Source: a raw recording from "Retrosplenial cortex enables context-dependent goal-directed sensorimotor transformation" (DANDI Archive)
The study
Thirsty head-fixed mice lick for water after a brief whisker deflection, rewarded in only one of two background noises; licking after a tone is always rewarded. The authors ask how context changes the flow of cortical activity from sensation to movement.

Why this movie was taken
It is one of many sessions, not chosen for its content. Awake mouse, left dorsal cortex, widefield through the skull; single cells are not resolved. GCaMP6f in layer 2/3 excitatory neurons (line inferred): brighter means more population calcium, but blood volume and movement also alter brightness. One dF/F panel, each pixel's 25th percentile subtracted, black -1.8% to white +3.8%, no haemodynamic, motion or bleaching correction. Anterior right, lateral up, midline at bottom; top right corner lies outside the brain. 200 frames, 0-29.85 s, each averaging 15 raw frames (0.15 s), smoothed, enlarged 2x; pixels 27.8 µm (before or after enlargement not stated). Pink noise, whisker not rewarded: whisker at 2.9 s (no lick response) and 12.9 s (first lick ~13.2 s); no-stimulus trial at 21.2 s (first lick ~21.7 s); no water. Approximate positions (% from left, top): whisker S1 (36,42), whisker S2 (34,26), tongue/jaw S1 (61,41), tongue/jaw M1 (74,52), whisker M1/M2 (70,81), retrosplenial (43,90).

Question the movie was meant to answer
Does cortical brightness change around whisker deflections and licks in this context, and if so where and when?

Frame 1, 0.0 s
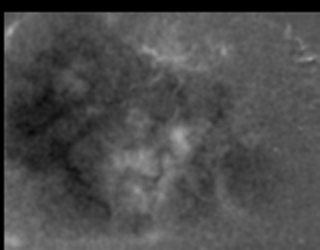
Layer 2/3 excitatory neurons across the left dorsal cortex of an awake mouse are being read out as pooled GCaMP6f calcium, which rises when a local population fires. In other work on whisker tasks, a brief deflection travels through brainstem and thalamus to whisker S1 and S2, then quickly reaches whisker motor cortex. If the mouse licks, tongue and jaw areas join in, and activity often spreads widely. Here pink noise signals that whisker deflection earns nothing, so the movie probes how far the sensory signal travels when the mouse should withhold licking, and what changes when it licks anyway.

Nearly 3 s before the first deflection, the cortex is not silent but patchily active. Populations medial and anterior to whisker S1 sit modestly above baseline, in several patches including a compact one posteromedial to tongue/jaw S1, probably limb or trunk somatosensory cortex. That could reflect posture, limb movement or spontaneous activity. Whisker S1 and S2 are not selectively raised, posterior cortex lies below its usual low level, and frontal motor areas are near baseline. Thin branching lines follow surface vessels, so blood volume or slight motion contributes to the pattern, and a single frame cannot separate these from calcium.

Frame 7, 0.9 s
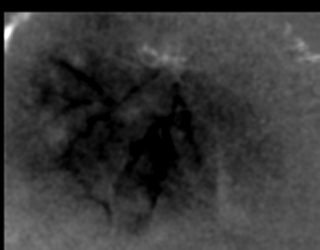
Blood flow is probably now outweighing calcium in somatosensory cortex: surface vessels seem to dilate and fill after the activity seen at the start, and haemoglobin absorbs more of the light. The active patches medial and anterior to whisker S1 persist to about 0.3 s and are fading by 0.5 s, as dark branches sharpen between them. From 0.6 s these branches widen and the tissue between them sinks, until by 0.9 s much of the formerly active territory is at the display floor. Starting along vessels and lagging the activity by several hundred milliseconds fits neurovascular coupling better than neuronal silencing alone. A GFP mouse in the same task shows the same vessel-to-tissue darkening, down about 2% in this territory, so blood alone can produce it; falling calcium probably adds to it here.

Vessel edges look briefly embossed at 0.2 s, suggesting the mouse moved, which could also have helped drive the response. Whisker motor cortex stays at baseline, but retrosplenial cortex has slipped about 0.7% below its level at 0.3 s. No stimulus has been delivered, so this is spontaneous, and similar dips after later whisker deflections should not be read as inhibition.

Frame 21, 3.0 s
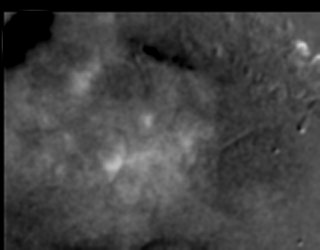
Whisker S1 shows no clear selective response here. In the frame starting about 0.1 s after deflection, a broad rise across parietal and somatosensory cortex is strongest in a band medial and anterior to whisker S1, probably trunk and limb cortex. Smaller foci lie anterior to whisker S1 and posterolateral to it. The band was already faintly visible at 2.7 s, before the stimulus, and grew sharply in the next frame, which spans the deflection, so part of this activity probably belongs to a body movement or arousal change. Embossed vessel edges over lateral and frontal cortex, with a dark streak along a lateral vessel, show that the tissue shifted, also from 2.7 s. In another session with the same unrewarded noise, this mouse's whisker S1 and S2 lit up as two separate foci 0.1 to 0.4 s after the deflection. No such pair stands out here, so any whisker-evoked component is small. Frontal motor areas stay near or below baseline, matching the absence of licking.

Before this, the vascular dip deepened and spread from vessels into tissue by 1.2 s, shifted toward posterior and retrosplenial cortex by 1.7 s, then had mostly lifted by about 2.6 s. That slow course supports a blood-volume contribution.

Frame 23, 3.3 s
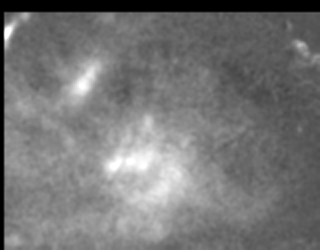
Parietal and somatosensory populations are still recruiting excitatory activity about 0.4 s after the deflection. The patch posterolateral to whisker S1 and the band medial to it brighten step by step; the band resolves into a row of compact foci, with an arc lighting up anteromedial to them. Meanwhile the embossed vessel edges and dark lateral streak fade, so growing displacement is unlikely to explain these gains, which argues for a real calcium contribution.

In other work, a brief deflection evokes whisker S1 activity within tens of milliseconds, so this slow build-up suggests continuing input, probably from trunk or limb movement and arousal. The mapped whisker S1 site rises little compared with these foci. The posterolateral patch could be auditory or posterior whisker-related cortex; the approximate map cannot decide.

Retrosplenial and medial frontal cortex, including near whisker M1/M2, rise mildly. Tongue/jaw areas gain no strong focus, consistent with no lick.

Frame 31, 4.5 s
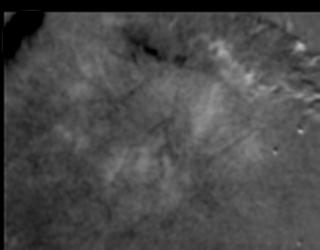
Limb and trunk somatosensory cortex reaches a strong, synchronous peak of excitatory activity about 0.9 s after the deflection, then quiets quickly. The row of foci and the arc merge into one large bright domain by 3.8 s, while the posterolateral patch is already fading, so the two populations do not share one time course. The domain is waning by 3.9 s and largely gone by 4.3 s. This late peak outside whisker S1 fits feedback from a body movement better than the whisker volley itself, though the deflection may have triggered that movement.

As the domain fades, activity extends anterolaterally to the edge of tongue/jaw S1, leaving weak patches near tongue/jaw S1 and M1 at 4.5 s. With no lick detected, this could be a small jaw or forelimb movement. Dark vessel branches and sub-baseline posterior and retrosplenial cortex suggest blood filling is again speeding the drop, while embossed lateral frontal vessels show renewed tissue motion.

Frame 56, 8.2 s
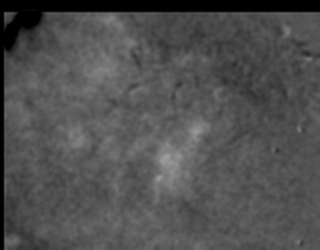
The cortex completes another slow dip-and-recovery cycle, rebounds broadly, then shows a weak focal pattern without any stimulus. By 5.1 s, vessel branches darken through the limb and trunk cortex that had just peaked, and by 5.7 s the darkening has become a diffuse domain. It has largely lifted by 6.3 s. This vessel-to-tissue sequence, lasting about a second where activity was strongest, again fits blood filling, although falling calcium may contribute.

Most of cortex brightens as the dip lifts, and the rise is nearly complete by 6.3 s while the tissue is still. It is smooth and carries bright vessel branches, so part of it is probably blood leaving. Posterior somatosensory and medial patches stand out only at 6.6 to 6.9 s, when frontal cortex is already falling. The lateral vessel streak, bright until now, goes dark at about 7.0 s, so the mouse probably moved after this pattern began. At under 2% the patches are weaker and more diffuse than the limb/trunk peak at 3.8 s, so they say little about whether that peak was stimulus-driven.

By 7.7 s activity has shrunk to a patch near whisker S2 and a medial focus, while retrosplenial and medial frontal cortex dip. At 8.2 s the lateral patch has weakened and activity is concentrated in a medial strip, probably hindlimb and forelimb S1, suggesting limb feedback.

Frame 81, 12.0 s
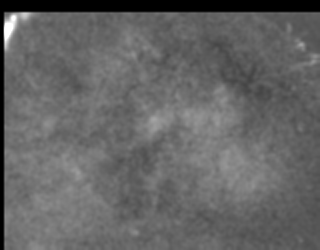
Limb and trunk somatosensory cortex fires its strongest burst since the post-deflection peak, and activity then shifts into frontal motor cortex, all before the second deflection. The medial strip flares within two frames to an intense focus at 8.6 s, as the lateral frontal vessels and posterolateral edge flip contrast, suggesting a body movement. Branches running to the midline and toward whisker M1/M2 brighten briefly at the same moment. The focus slides posteromedially by 8.9 s with an arm toward tongue/jaw S1, then by 9.4 s activity has moved anterolaterally and covers most of somatosensory cortex. The first step, more than 1% in one frame, is faster than any change at this site in a GFP mouse, which favours calcium.

By 10.2 s this territory is dark along vessel branches, becoming a diffuse dip by 10.8 s that lifts by 11.4 s, again probably blood filling. Meanwhile a band past tongue/jaw S1 and M1, reaching toward whisker M1/M2, stays raised, narrowing to a patch near tongue/jaw M1 that is weak by 12.0 s. It probably reflects orofacial or forelimb movement; no lick is listed here, but slow blood changes could prolong it.

A weak focus anterior to whisker S1 and dark lateral frontal vessels remain, so the next deflection meets an unsettled baseline.

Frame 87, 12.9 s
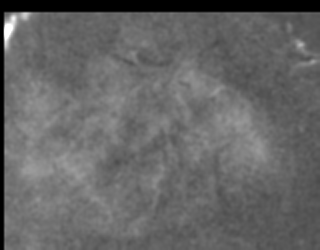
Tongue and jaw motor cortex re-engages before the second whisker deflection. The limb/trunk focus anterior to whisker S1 fades by 12.3 s, while the weak patch near tongue/jaw M1 sharpens into a strip. By 12.4 s this peaks as two foci flanking tongue/jaw M1, the anteromedial one toward anterolateral motor cortex (ALM), with a tail running posterolaterally past tongue/jaw S1. It weakens by 12.6 s, then partly returns at 12.8-12.9 s.

The first listed lick comes at about 13.2 s, so the strip may reflect small orofacial movements or a drive to lick that is already raised; ALM activity contributes to lick planning in other work (PMC8285666). That is a guess, but it means frontal activity around this lick cannot be credited to the whisker alone. The tissue is nearly still throughout, and the foci are too broad to be vessel edges, so displacement does not explain them.

Posterior populations rise mildly, while dark branches in central somatosensory cortex probably reflect blood filling. The frame starting at 12.9 s covers the first 0.15 s after the deflection. In it, sites at whisker S1 and S2 rise faintly together, by about 0.4% and 0.3% more than the rest of cortex. Equal paired rises occurred earlier without a stimulus, so this is at most a weak candidate for a whisker response.

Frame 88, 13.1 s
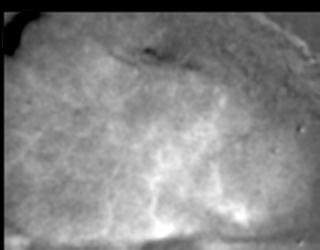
Widespread cortical recruitment and an abrupt movement arrive together, within about 0.3 s of the deflection and just before or around the first listed lick at about 13.2 s. Somatosensory, parietal, retrosplenial and frontal populations all rise in one frame step. A mild patch at whisker S2 stands out, but whisker S1 gains no distinct focus. The strongest rises are medial: a compact focus close to whisker M1/M2 and another near the midline, posterior to it. In other whisker tasks, medial frontal cortex activates before licking, so this could be part of the lick command.

The anatomy argues for caution. Vessels that were dark or faint now shine as branches running into both medial foci, the posterolateral edge flips from bright to dark, and the midline border is displaced. In a GFP mouse the same branches and midline brighten around a rewarded lick, so blood or displacement contributes. But that change is slower, while whisker M1/M2 here rises almost 3% in one frame. The vessel lines add only about 0.5% to a broad rise of more than 2%, and the same edge flip at 1.5-2.0 s and 2.7-3.2 s brought no medial foci. Calcium is therefore probably a large part. The earlier tongue/jaw M1 strip no longer stands out, so whisker input, lick preparation and movement cannot be separated.

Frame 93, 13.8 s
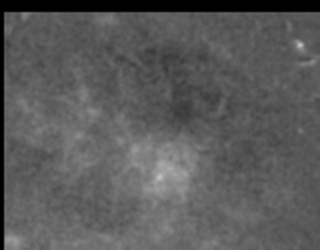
Limb and trunk somatosensory cortex peaks at 13.2 s, about when the first lick is listed, as medial populations merge into a saturated domain and the foci near the midline and whisker M1/M2 strengthen. The whole cortex then falls steeply from 13.3 to 13.8 s, faster than the slow blood-volume dips seen earlier, so falling calcium probably dominates.

The posterolateral edge and lateral vessel flip back in a single step by 13.5 s, but the medial foci decline smoothly before, during and after it, losing most of their signal over about half a second. That decay does not follow the displacement and is plausible for GCaMP6f, although changing blood volume may add to it. A lick command or feedback from the lick could therefore contribute to these foci. The limb/trunk patch outlasts them as a broad, non-vascular domain, so it probably holds real activity too, perhaps feedback from body movement accompanying the lick.

Tongue/jaw M1 keeps no distinct focus after the lick onset, while cortex around and lateral to tongue/jaw S1 dips by 13.8 s, possibly early blood filling. Whisker S1 has only faint activity nearby, so no clear whisker response emerges.

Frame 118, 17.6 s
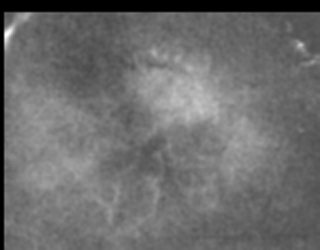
Frontal and face-related somatosensory cortex become active together 2 to 4 s after the first listed lick, following another large dip. At 14.4 s limb and trunk cortex, just active, is dark; by 15.0 s the dip arcs laterally through tongue/jaw S1, with a separate patch near whisker S2. It largely lifts by 15.6 s, as blood filling after strong activity would, though falling calcium probably contributes.

Two populations emerge from the dip in the same frame at 15.3 s and peak together above 2% at 15.9 s: one medial to tongue/jaw M1, on the side of anterolateral motor cortex, and one in lateral S1 between whisker S1 and tongue/jaw S1, perhaps a face or lip zone. The frontal patch then weakens, while the sensory focus works its way forward and becomes a broad domain over tongue/jaw S1 by 17.6 s, when tongue/jaw M1 itself begins to rise. This fits orofacial movement engaging motor and sensory cortex in parallel, perhaps continued licking or chewing, but later licks are not listed, and there is no clear motor lead.

Bright vessel branches suggest a blood-volume undershoot inflating the rise. Breadth alone does not prove calcium, because a GFP mouse shows broad tongue/jaw brightening of up to 2.8%; the compact, moving foci are better evidence.

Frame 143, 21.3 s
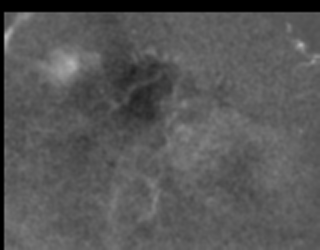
Activity passes from orofacial to more posterior somatosensory populations, with the tongue/jaw areas dipping in between. By 18.1 s the tongue/jaw domain forms a band from sensory to motor cortex, and by 18.8 s it sharpens to a compact focus at tongue/jaw S1 with a weaker patch near tongue/jaw M1. The band then collapses within about 0.3 s, tongue/jaw S1 losing 2.5% while the tissue stays still, and is below baseline from 19.1 to 19.5 s. So steep a step points to a sudden end of firing; the lasting dip in the same band fits blood filling after activity, and active suppression is possible.

Populations posteromedial to tongue/jaw S1, probably forelimb S1, and between whisker S1 and S2 then rise together from 20.1 to 20.7 s. With no stimulus, this suggests spontaneous limb or whisker movement. By 21.3 s both have quieted, and a dip covers the whisker-side patch and adjacent cortex.

A posterolateral patch flickers at 20.3 s and stands out from 20.9 s, before the no-stimulus trial at 21.2 s, so trial onset did not cause it. It lies about one patch-width posterior and lateral to the patch seen at 3.3 s, nearer the mapped auditory site, and is probably a different population. Tongue/jaw M1 shows no distinct pre-lick focus yet.

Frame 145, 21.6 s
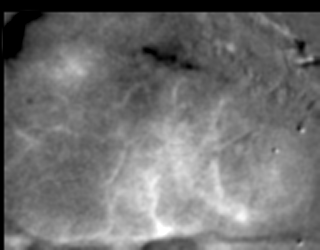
The cortex moves into a movement- and lick-associated state with no whisker deflection. By 21.5 s, before the listed lick, limb and trunk somatosensory populations and a weaker anterior frontal domain at anterolateral motor cortex (ALM) rise together. At 21.6 s, around the lick at about 21.7 s, a focus near whisker M1/M2 and another near the midline posterior to it intensify. This closely resembles the pattern at 13.1 s, so that pattern does not require whisker input and cannot be read as a whisker-evoked response. A weaker version near 8.6 s, with no listed lick, suggests it may go with movement more generally.

The broad rise could reflect body movement and lick preparation, to which ALM contributes in other work (PMC8285666). It begins as the posterolateral edge darkens and the midline border shifts, and the medial foci again follow bright vessel branches. Displacement or reduced blood volume therefore contributes, but the vessel lines are a small part of the rise, and similar edge shifts after 14 s brought no medial foci. The broader limb/trunk domain is less tied to vessels and more likely includes calcium.

The posterolateral patch persists but softens, while the whisker-side dip partly lifts. Tongue/jaw M1 still has no distinct focus.

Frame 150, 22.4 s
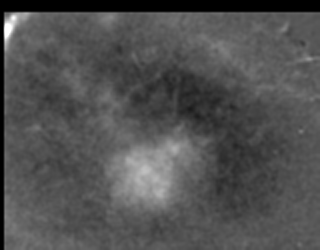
Limb and trunk somatosensory cortex again stays active after the lick, while most other populations fall back. The foci near whisker M1/M2 and the midline peak at 21.8 s, just after the listed lick, then largely vanish by 22.2 s as their bright vessel branches fade and the posterolateral edge flips to bright. Here the two reversals run in parallel, so displacement may carry part of the signal, but after the 13.2 s lick the foci faded without following the edge, and falling calcium is likely to contribute in both. The limb/trunk domain instead condenses into a compact, non-vascular patch that begins weakening at 22.4 s, so it probably holds real calcium, perhaps feedback from body movement.

A dip arcs from anterior to whisker S2 through tongue/jaw S1 toward tongue/jaw M1 by 22.2 s and deepens by 22.4 s. Its thin vessel branches stay slightly bright, so filling of surface vessels is not evident; falling calcium or blood filling within tissue could contribute. The posterolateral patch fades, leaving a faint band near whisker S1. Much of the sequence after the 13.2 s lick thus recurs without whisker deflection, linking it to licking or movement.

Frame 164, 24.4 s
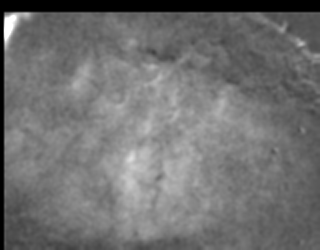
The mouse probably makes a vigorous body movement after the lick, and limb, trunk and then much of dorsal cortex become active again. From 22.6 to 23.4 s tissue displacement dominates, the largest of the recording so far: vessels and lateral frontal cortex are strongly embossed, and the posterolateral edge and lateral vessel turn dark. Yet the foci at the midline and whisker M1/M2 do not return with it, so displacement alone did not make them around the licks. The previous limb/trunk patch is faint at 22.6 s and lost by 23.1 s, but that general darkening mixes motion, falling calcium and possibly blood filling.

By 23.7 s the tissue is nearly realigned, making this the most readable moment. A strong limb/trunk domain, already hinted at by foci at 23.4 s, stands out with a posterolateral patch at the same place as the one at 3.3 s, not the more lateral patch of 21.3 s; both probably include real calcium. After a second, weaker shift at 24.1 s, the rise at 24.4 s is broader and flatter, covering the tongue/jaw territory that had dipped, while the limb/trunk peak is split by thin dark branches, perhaps early vessel filling. Such spread suggests movement feedback and arousal, possibly further licking, though later licks are not listed. Whisker S1 is not singled out.

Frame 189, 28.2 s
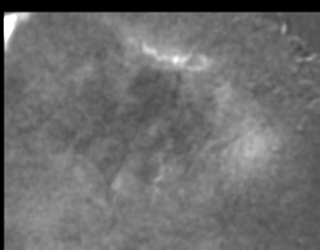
Limb and trunk somatosensory cortex fires another intense burst about 3.4 s after the listed lick, then orofacial cortex outlasts it. After another tissue shift at 24.6 s, a saturated domain fills the tissue medial and anterior to whisker S1 by 25.1 s, alongside the posterolateral patch at its 3.3 s and 23.7 s position, strengthening the case for real calcium at both. By 25.6 s both have largely collapsed, and dark branches cut into the posteromedial limb/trunk territory while retrosplenial cortex dips. The branches blur into a diffuse limb/trunk dip by 27.0 s that is largely lifted by 27.6 s, again fitting blood filling plus falling calcium.

Meanwhile brightness spreads across tongue/jaw S1 and M1 and climbs slowly, with whisker areas, to about 27.2 s. This rise is smooth and slow enough to match blood-related brightening in a GFP mouse, so its calcium share is uncertain. Cortex around tongue/jaw S1 fades first, joining a dip reaching toward whisker S2 by 28.1 s, while a compact focus regains strength at 28.2 s between tongue/jaw M1 and anterolateral motor cortex. This suggests continuing orofacial movement or motor drive. The lateral vessel stays bright from about 26 s, so displacement or altered vessel filling lingers, but the motor focus is compact and non-vascular.

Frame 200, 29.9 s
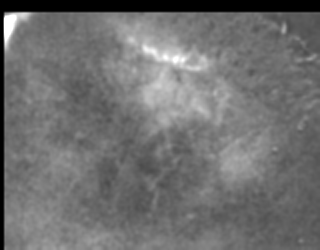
Orofacial cortex drives the closing seconds of the recording. The focus between tongue/jaw M1 and anterolateral motor cortex strengthens first, by 28.4 s, and grows by 28.8 s into a band reaching past tongue/jaw S1, so frontal cortex may lead slightly; posterior patches brighten too. Motor and sensory sites then rise and fall together: the band weakens at 29.1 s, returns at 29.3 s around a narrow streak beside tongue/jaw S1, then fades. The streak may be vascular, but the surrounding rise is broad.

At 29.9 s, mostly in a single frame, a domain fills the formerly dipped cortex between whisker S2 and tongue/jaw S1, while a weaker frontal patch sits medial to tongue/jaw M1. These are nearly the same two sites that peaked together at 15.9 s, which suggests a recurring pairing rather than a fixed motor-to-sensory order. The lateral vessel stays bright and the tissue still throughout, so new displacement explains little. Repeated orofacial movement and its feedback, perhaps licking, is likely but not listed. Limb/trunk tissue meanwhile darkens between faintly bright vessels, suggesting falling calcium or deeper blood filling.

Whisker S1 never showed a clear selective response; broad rises accompanied listed licks but also occurred without them.

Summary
Layer 2/3 excitatory neurons report their pooled firing as GCaMP6f calcium. In other work, a whisker deflection quickly activates whisker S1 and S2, then motor cortex (PMC8285666). In this recording, internally generated or movement-related activity dominated instead. Limb and trunk somatosensory cortex fired strong bursts at about 3.8, 8.6-9.4, 13.2 and 25.1 s, the second with no stimulus or listed lick nearby. Such bursts rose about twice as fast as any change at this site in a GFP mouse. Tongue/jaw and neighbouring frontal populations were active at 12.4 s, from 15.3 to 18.8 s, ending in an abrupt collapse, and again from about 25.6 s to the end. Their slower, broad rises are less certain, because GFP brightened there by up to 2.8%. Diffuse dips, often starting along vessels, followed several bursts (about 0.9, 5.7, 10.8, 14.4 and 27.0 s). They probably combine blood filling, which darkened the GFP mouse similarly, with falling calcium. Around both listed licks (13.1-13.2 and 21.5-21.8 s), much of dorsal cortex brightened, strongest medially, then dimmed within about half a second. Limb and trunk activity outlasted that reversal.

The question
Partly. Brightness changed around both listed licks: broad rises, with foci near whisker M1/M2 and the midline, appeared at 13.1 and 21.6 s, beginning just before or around lick onset. The second had no deflection, so whisker input is not required. Vessel-shaped branches and a displaced midline border prevent a clean reading as lick command, though they are a small part of the rise. After the 2.9 s deflection, parietal and limb/trunk cortex rose (3.0-3.8 s), but the band was faintly present beforehand and a comparable burst occurred without a stimulus. Whisker S1 showed no clear selective response to either deflection, although the same mouse in another unrewarded pink-noise session lit whisker S1 and S2 distinctly at the same time resolution. A faint paired rise at 12.9 s is no larger than others without a stimulus. With only two deflections, an unsettled baseline and no rewarded-context comparison here, the movie cannot show a context effect.

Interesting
1. The frames at 13.1 and 21.6 s share nearly the same map (correlation of the changes 0.92) despite different stimuli, and weaker versions appear near 8.2-8.6 and 24.9 s without a listed lick. This could be a stereotyped movement state that includes licking. Displacement alone is unlikely: the same edge shift often occurred without the medial foci. Blood remains possible in part, since a GFP mouse showed similar branches around a lick, though more slowly. I am confident of the resemblance, less of its cause. A calcium-independent channel and body video would separate these.

2. Two neighbouring posterolateral patches behaved differently. One was active at 3.3, 23.7 and 25.1 s alongside limb/trunk cortex. Another, more lateral and nearer the mapped auditory site, was active at 20.3 s and from 20.9 to 21.6 s, starting before the no-stimulus trial. They could be posterior whisker-related and auditory cortex, driven by self-motion, sound or arousal. I am moderately confident that the activity is neural and the sites differ, less so of identity. Tone and whisker mapping would test this.

3. A frontal site medial to tongue/jaw M1 and a lateral face-related S1 site rose together at 15.3-15.9 s and again at 29.9 s. Around 28.4 s frontal cortex led slightly; at 17.6-18.0 s tongue/jaw S1 led M1. Orofacial motor and sensory cortex may therefore be engaged in parallel, with no fixed order; confidence is low because blood volume could alter the timing. Jaw tracking with haemodynamic correction, then brief inhibition of tongue/jaw M1, would test it.

